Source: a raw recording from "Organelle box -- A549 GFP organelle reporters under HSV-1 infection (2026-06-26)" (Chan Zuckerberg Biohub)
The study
Live human lung adenocarcinoma cells (A549), each well carrying one GFP-tagged organelle marker, are left uninfected or given mCherry-tagged herpes simplex virus 1 (HSV-1) at MOI 3 and imaged on a spinning-disk confocal every 3 h.

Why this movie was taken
It is one of 32 infected fields (wells B3, C3) with this marker, alongside 9 uninfected fields (well A3), collected to follow organelles during infection; it was not chosen for what it shows. Four panels show one field. Top left: GFP-tagged SLC3A2, a plasma membrane marker, as a maximum projection that may not span the cells' whole depth. Top right: label-free phase reconstructed from brightfield, one plane. Bottom left: the virus's mCherry, which fills infected cells, one plane. Bottom right: Hoechst (DNA), one plane. There are 7 frames, at 0, 3, 6, 9, 12, 15 and 18 h after virus was added; 0.352 µm per pixel. Cells can move, divide or detach unseen between frames. Fluorescence is shown with gamma 0.7 and fixed contrast, and the brightest parts can saturate; bleaching, drift and focus are uncorrected. Fields of one well may overlap and are not independent replicates.

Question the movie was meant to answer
Over 18 h after HSV-1 is added, what, if anything, changes in the plasma membrane marker, cell shape, viral mCherry and DNA stain, and when?

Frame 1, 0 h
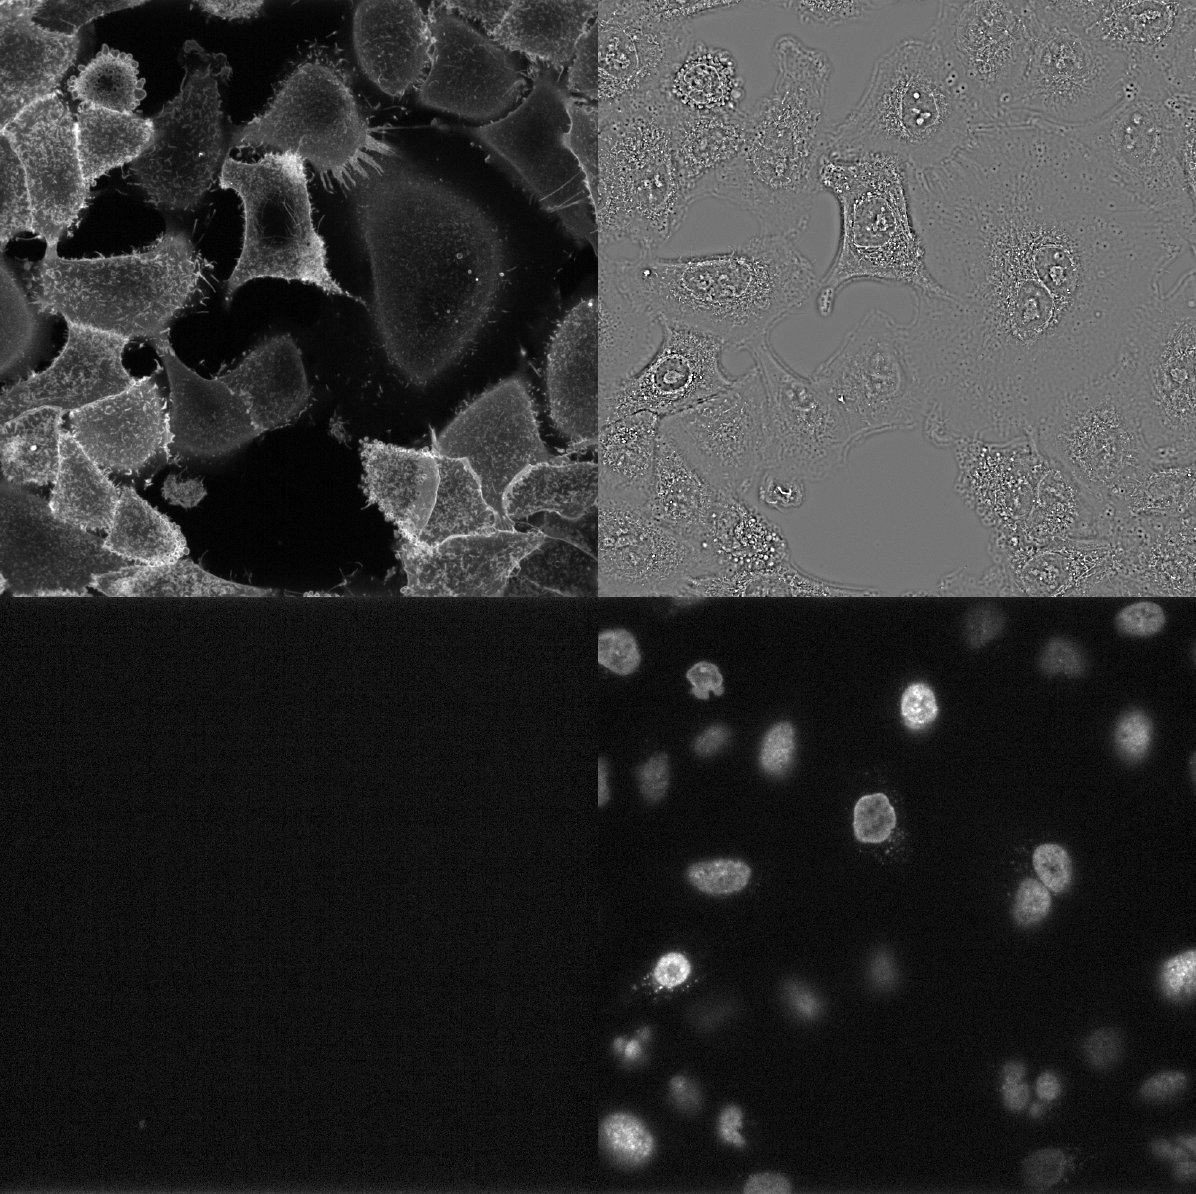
These A549 lung carcinoma cells are still in a pre-expression state: virus has just been added and no cell shows mCherry above background, as expected before any viral genome has been delivered and transcribed. SLC3A2 (CD98 heavy chain) is a surface glycoprotein that pairs with amino-acid transporters such as LAT1 and binds β-integrins, so its GFP tag outlines the membrane that HSV-1 must cross. In other work, the virus binds surface receptors and fuses, capsids travel to the nucleus, and viral replication there displaces host chromatin while the cytoskeleton and adhesions are remodelled. The experiment asks when such changes reach the cell surface.

The cells form spread, adherent islands with gaps between them. SLC3A2 marks the surface, short microvillus-like projections, cell–cell borders and long fibres at free edges, probably retraction fibres or filopodia. Its level varies widely between cells; the large, flat binucleate cell is dim. Most nuclei are smooth ovals with textured DNA and visible nucleoli.

The population is not uniformly healthy, however: one cell is rounded and blebbed, small ring-like blebs or vesicles line some margins, and several nuclei are lobed or fragmented. These features precede detectable viral expression, so later examples cannot automatically be credited to infection.

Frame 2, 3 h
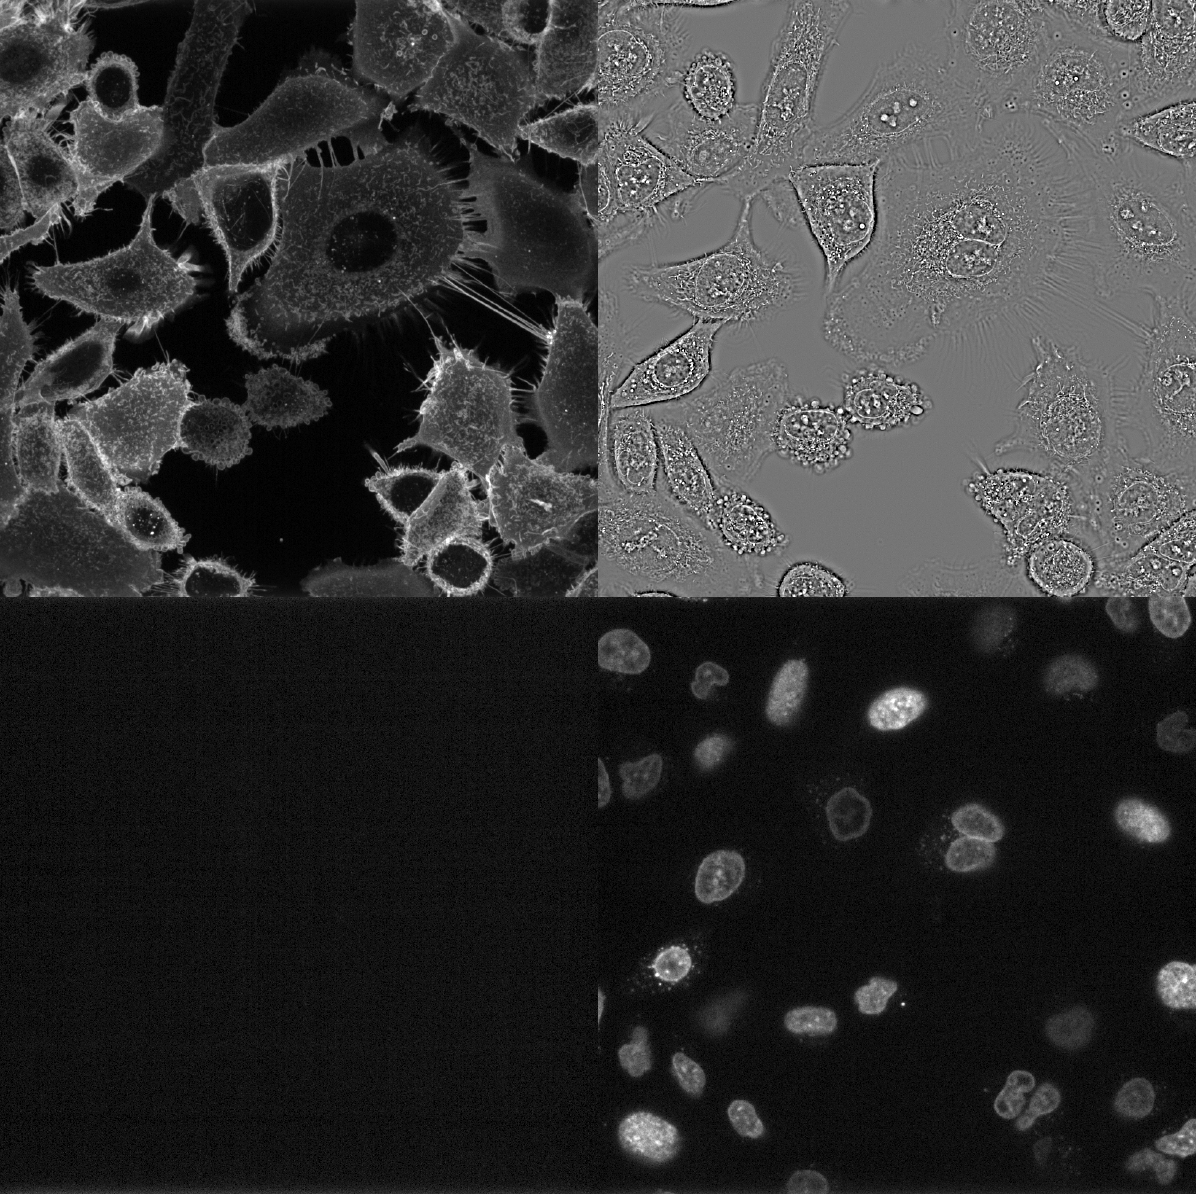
Some cells are pulling in their margins and losing contact with neighbours, although none yet shows mCherry above background. The clearest case is the pair of flat, dim cells beside the central gap: both have contracted into compact bodies covered in blebs, and one nucleus has become lobed. Blebs usually form where actomyosin pressure pushes membrane off a weakened cortex. Elsewhere, spiky SLC3A2-marked edges and taut parallel strands between separating cells are probably retraction fibres, left where adhesions held. The response is uneven: one cell in the upper island has instead elongated, the binucleate cell is still broadly spread, and the cells together cover about as much of the field as before (roughly three quarters).

Uninfected fields show no comparable rounding over the same 3 h, apart from an occasional dividing cell, so ordinary motility or imaging stress is a poor explanation. Virus entry, early viral gene products or something else in the inoculum could drive this before the reporter is detectable.

Several cells now have dark SLC3A2 centres, most likely because the stack misses their tops, not because membrane was lost. Focus may similarly explain the rim-like DNA in some nuclei, and part of the binucleate cell's earlier dimness.

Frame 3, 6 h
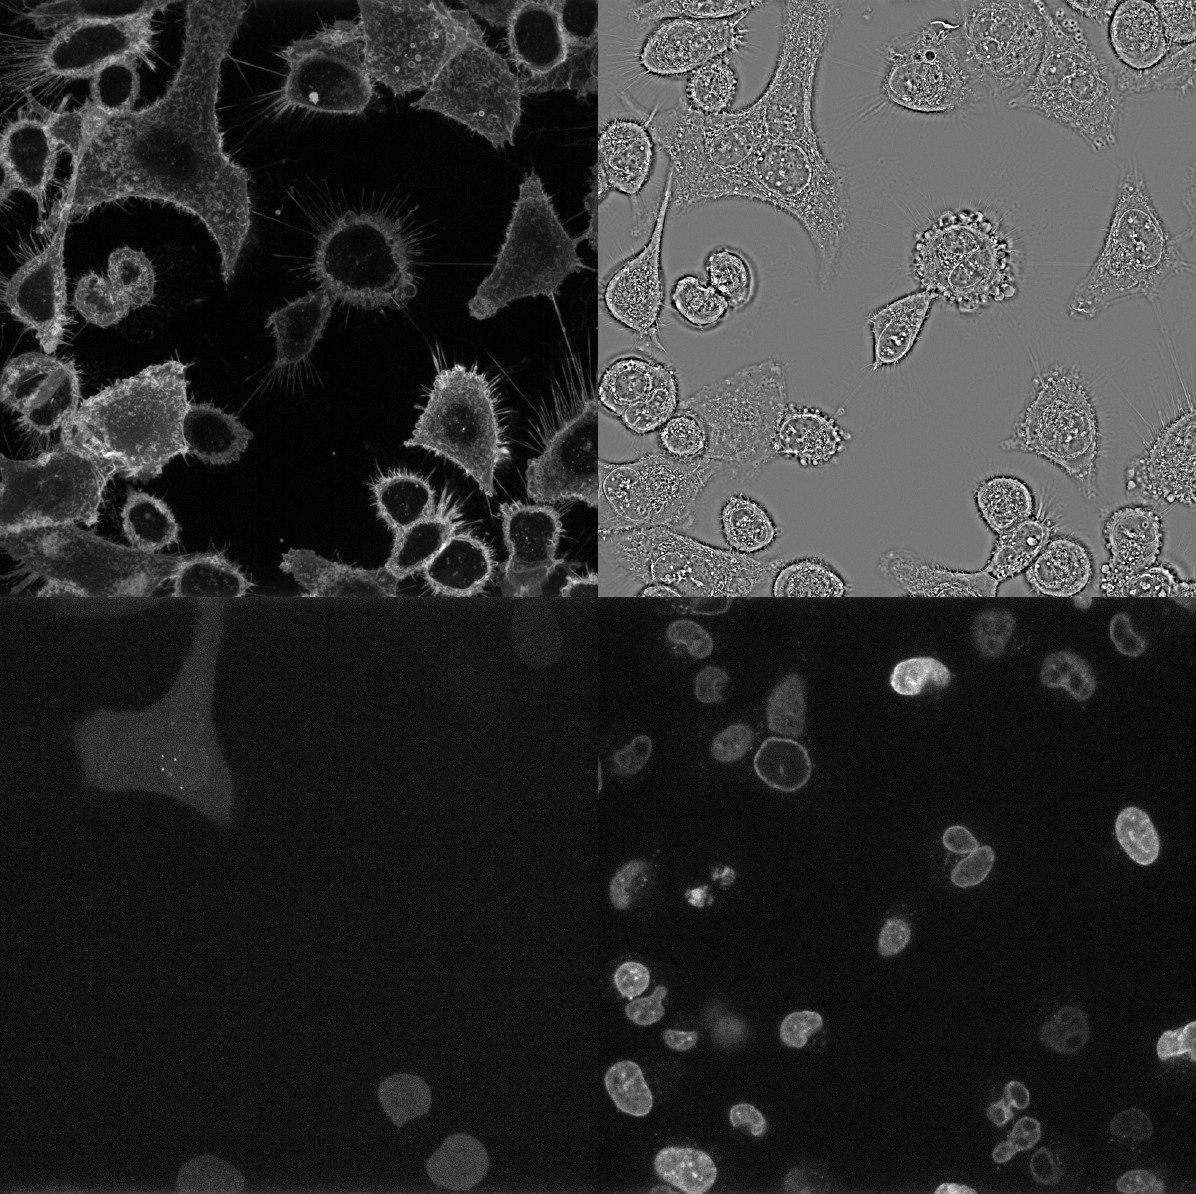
Viral gene expression has now become detectable in a minority of cells, about a sixth of the area cells cover: mCherry fills the large spread cell beside the upper-left cluster and, somewhat more brightly, two rounded cells in the lower-right group; a few others, including one flat upper-island cell, are only just above background. In the spread cell, a few mCherry puncta lie over or beside a large nucleus whose DNA is confined to a thin rim. A neighbouring nucleus in the same plane keeps its filled texture, so focus alone, my earlier suggestion, is a poor explanation here; replication compartments pushing chromatin outward are more likely.

This interval brings the main loss of spreading: cells shrink from about 76% to 55% of the field, while uninfected cells spread further. Shape is not tied to reporter level. The huge binucleate cell has collapsed into a blebbed body without visible mCherry, its radial SLC3A2-marked fibres probably tracing its former footprint, while the mCherry-positive spread cell stays flat. Infection below reporter detection is thus a likely cause; in other cells, HSV-1 suppresses many integrin-adhesion genes through its vhs protein [PMC7925104]. SLC3A2 still outlines the shrunken cells, so the surface is mainly being reshaped.

One mCherry-negative pair of rounded bodies holds clumped DNA, from apoptosis or an abnormal division.

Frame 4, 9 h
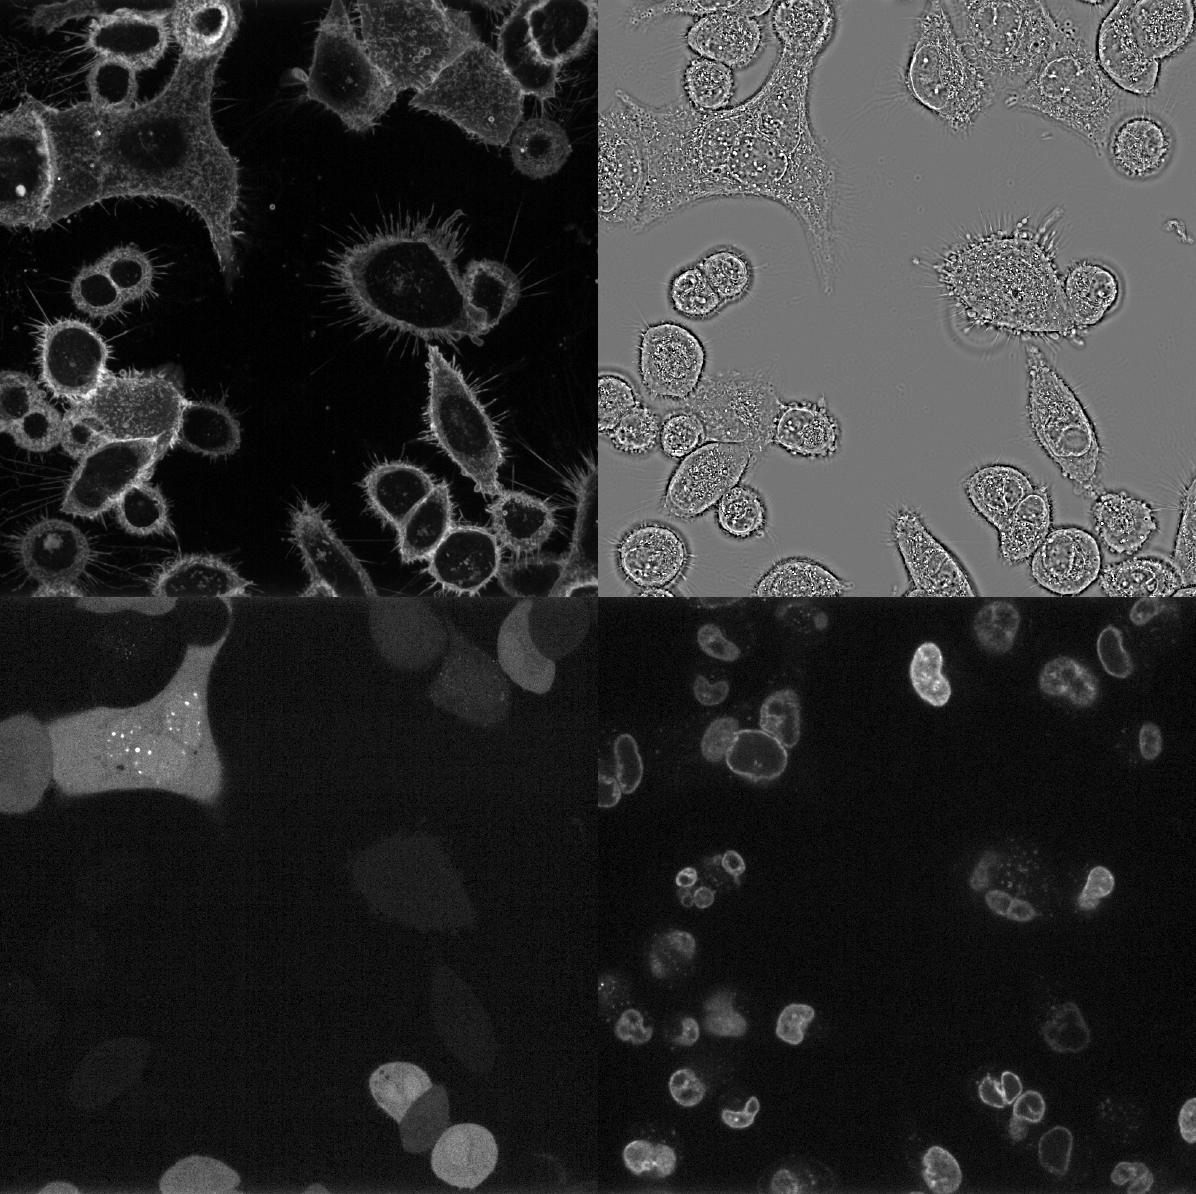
Viral gene expression is now both rising and spreading through the population, detectable over about half the area cells cover. The spread cell's mCherry has more than tripled, and new puncta lie over its other two clustered nuclei. One of these, formerly filled, now has patchy, more peripheral DNA; the other has puncta but keeps its filled DNA, so puncta need not mean cleared chromatin, and their identity is untested. Its left neighbour has become mCherry-positive and the two flat upper-island cells have brightened. The island pair keep DNA across their nuclei, though one is broken by dark gaps, so full chromatin clearing can lag the reporter.

Retraction continues among the flat lower-left cells, but is not one-way: the collapsed binucleate cell, if followed correctly, has lost most of its blebs and respread with a spiky margin while acquiring faint mCherry. Cortical tension and adhesion thus remain adjustable, and blebbing was not its death. SLC3A2 still outlines cell surfaces and contacts.

The abnormal pair, barely above background in mCherry, now contains several small, ring-like nuclei, favouring my abnormal-division reading over apoptosis.

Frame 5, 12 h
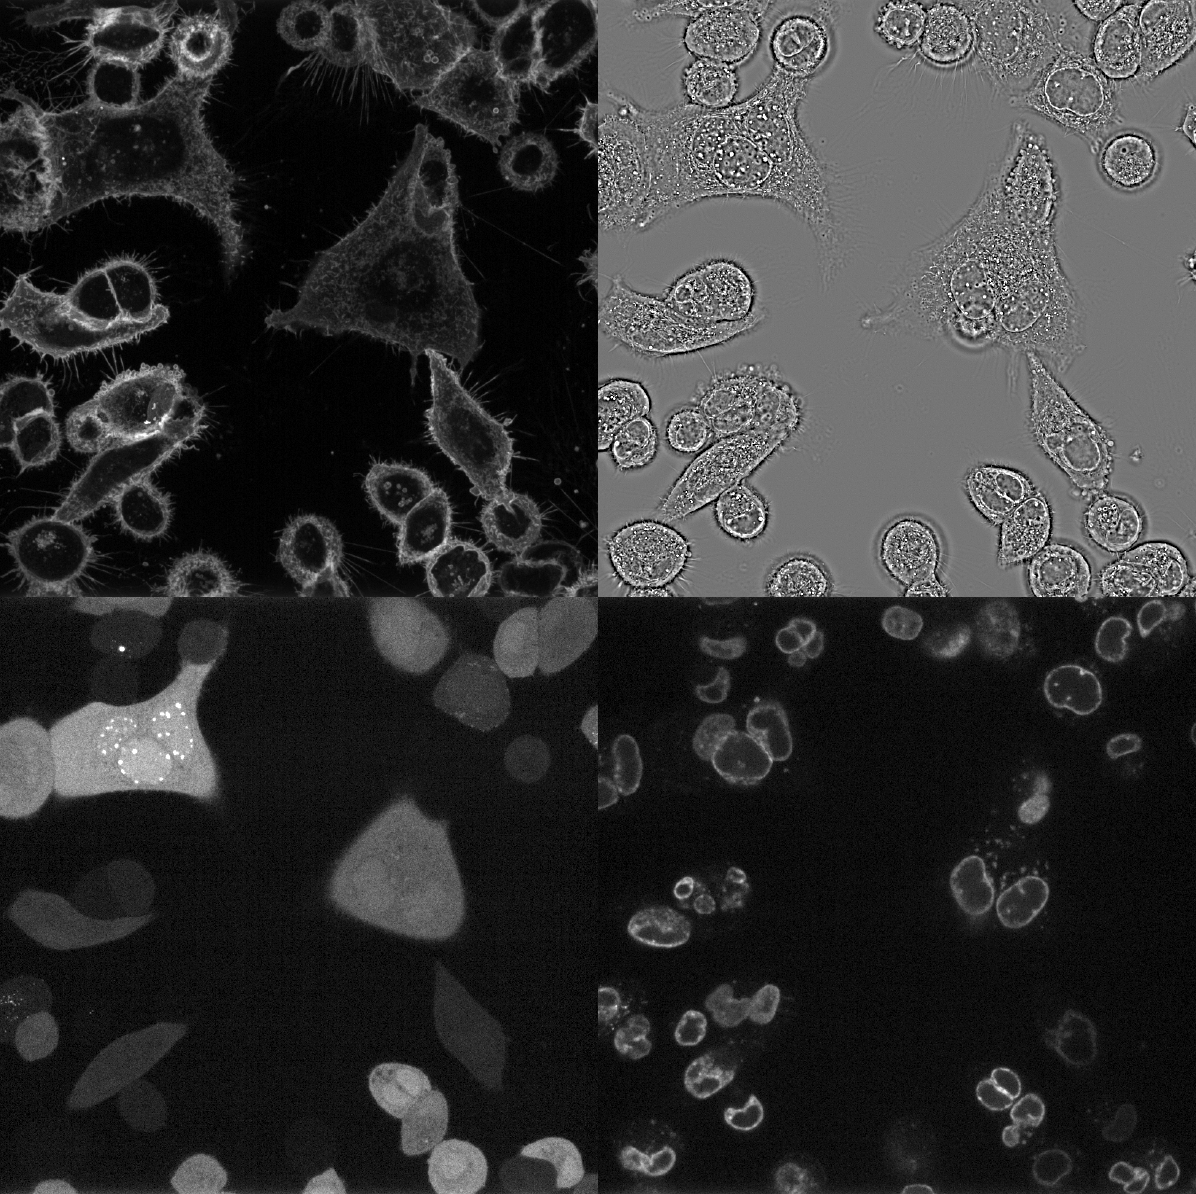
Viral gene expression now reaches most cells, and chromatin is being rearranged in those already expressing it: about three in ten measurable nuclei have DNA drawn into a rim, twice the share at 9 h, whereas such nuclei are rare in uninfected fields at any time. The flat upper-island cell, mCherry-positive with DNA still across its nucleus at 9 h, now has a broad nucleus with DNA confined mainly to a thin rim, consistent with expanding replication compartments, which displace host chromatin to the nuclear edge in other cells [PMC6832731]. In the brightest cell, mCherry is about 1.2-fold enriched in the large nucleus, and puncta persist around all three nuclei. Their peripheral arrangement, and the upper-island nucleus clearing without such bright puncta, further weaken my link between puncta and replication compartments.

The binucleate cell has brightened about eightfold and respread into a broad triangle, showing two rim-stained nuclei already enriched in mCherry; infection has not abolished adhesion or spreading. Conversely, the flat mCherry-negative cell in the lower-left cluster has contracted and blebbed, so shape still does not track reporter level. The abnormal multinucleated pair now expresses clearer mCherry, further evidence against early apoptosis.

SLC3A2 still outlines surfaces; ring-like internal signals in the lower-right group may be endocytic vesicles or projected surface folds.

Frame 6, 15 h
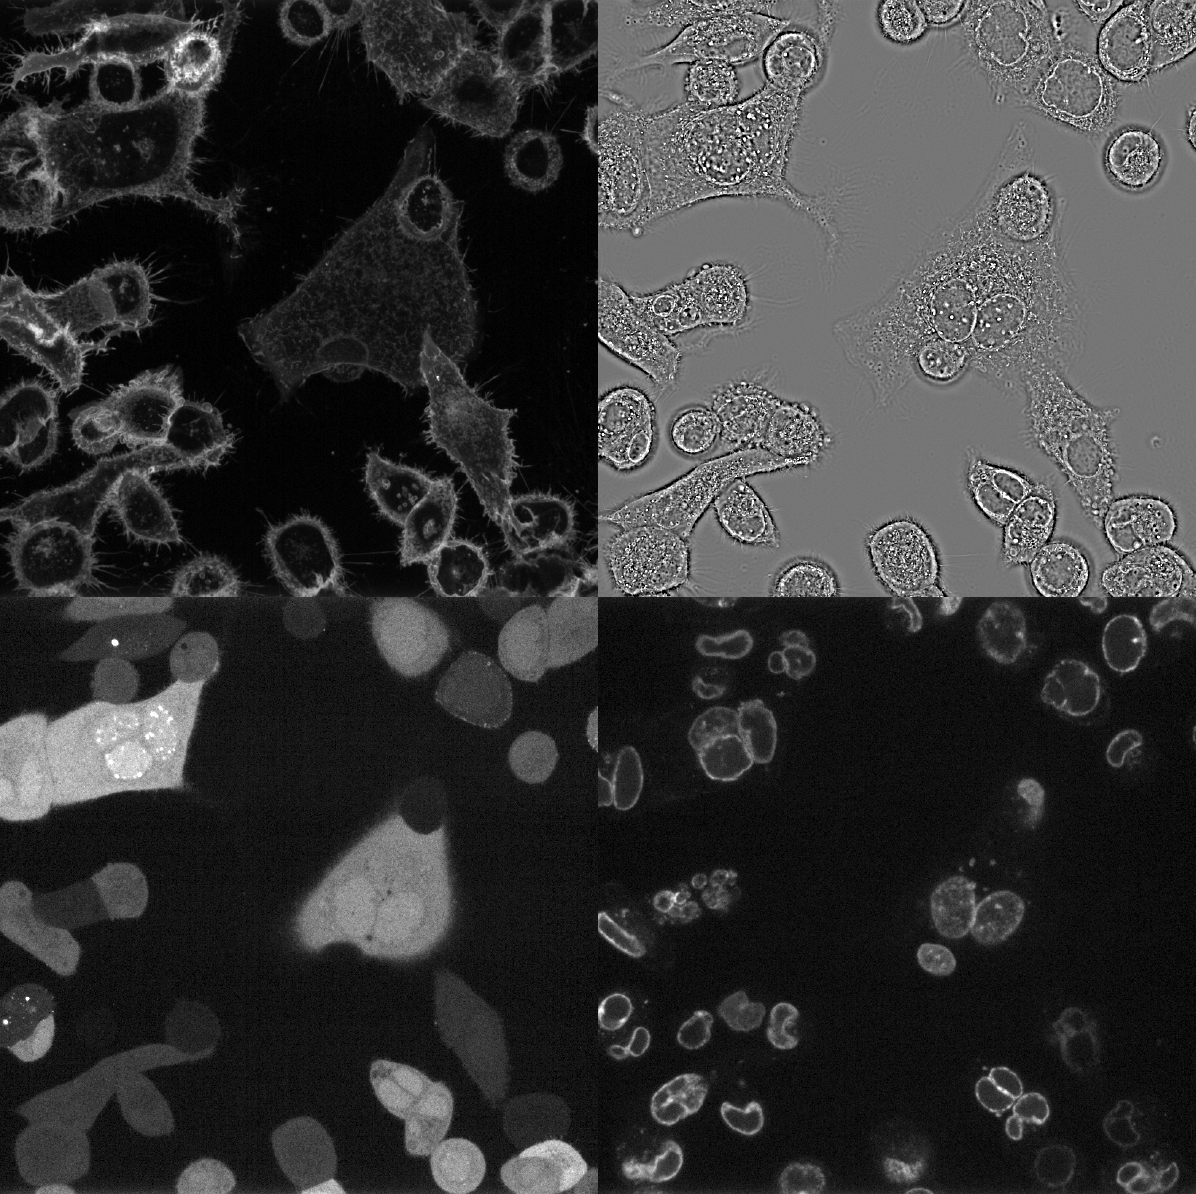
Viral gene expression keeps building, and the reporter stays enriched in nuclei of the most advanced cells. In the brightest cell, mCherry now stands about 1.2- to 1.35-fold above the cytoplasm in all three nuclei, with puncta still largely near their edges. In the binucleate cell, cytoplasm and nuclei have brightened together by about two thirds, so its nuclei look more distinct but their enrichment, about 1.2-fold, is unchanged from 12 h. Whether enrichment reflects nuclear retention or changed nuclear transport is untested. Several rounded cells along the lower edge, barely detectable at 12 h, have become mCherry-positive, so onset remains staggered.

The binucleate cell's DNA has gone from rims to a filled, patchy texture in this plane, so its 12 h rims are weaker evidence for replication compartments; focal position could explain the reversal. The upper-island nucleus keeps its rim.

Cells remain motile as expression rises: the binucleate cell stays broadly spread, and the lower-left spindle cell has extended further. The abnormal pair has flattened, with unequal mCherry suggesting separate cytoplasms. SLC3A2 still outlines surfaces but is dimming, by about a fifth across cell-covered area since 6 h and more on one flat upper-island cell; uninfected fields show no such fall, so bleaching alone does not explain it.

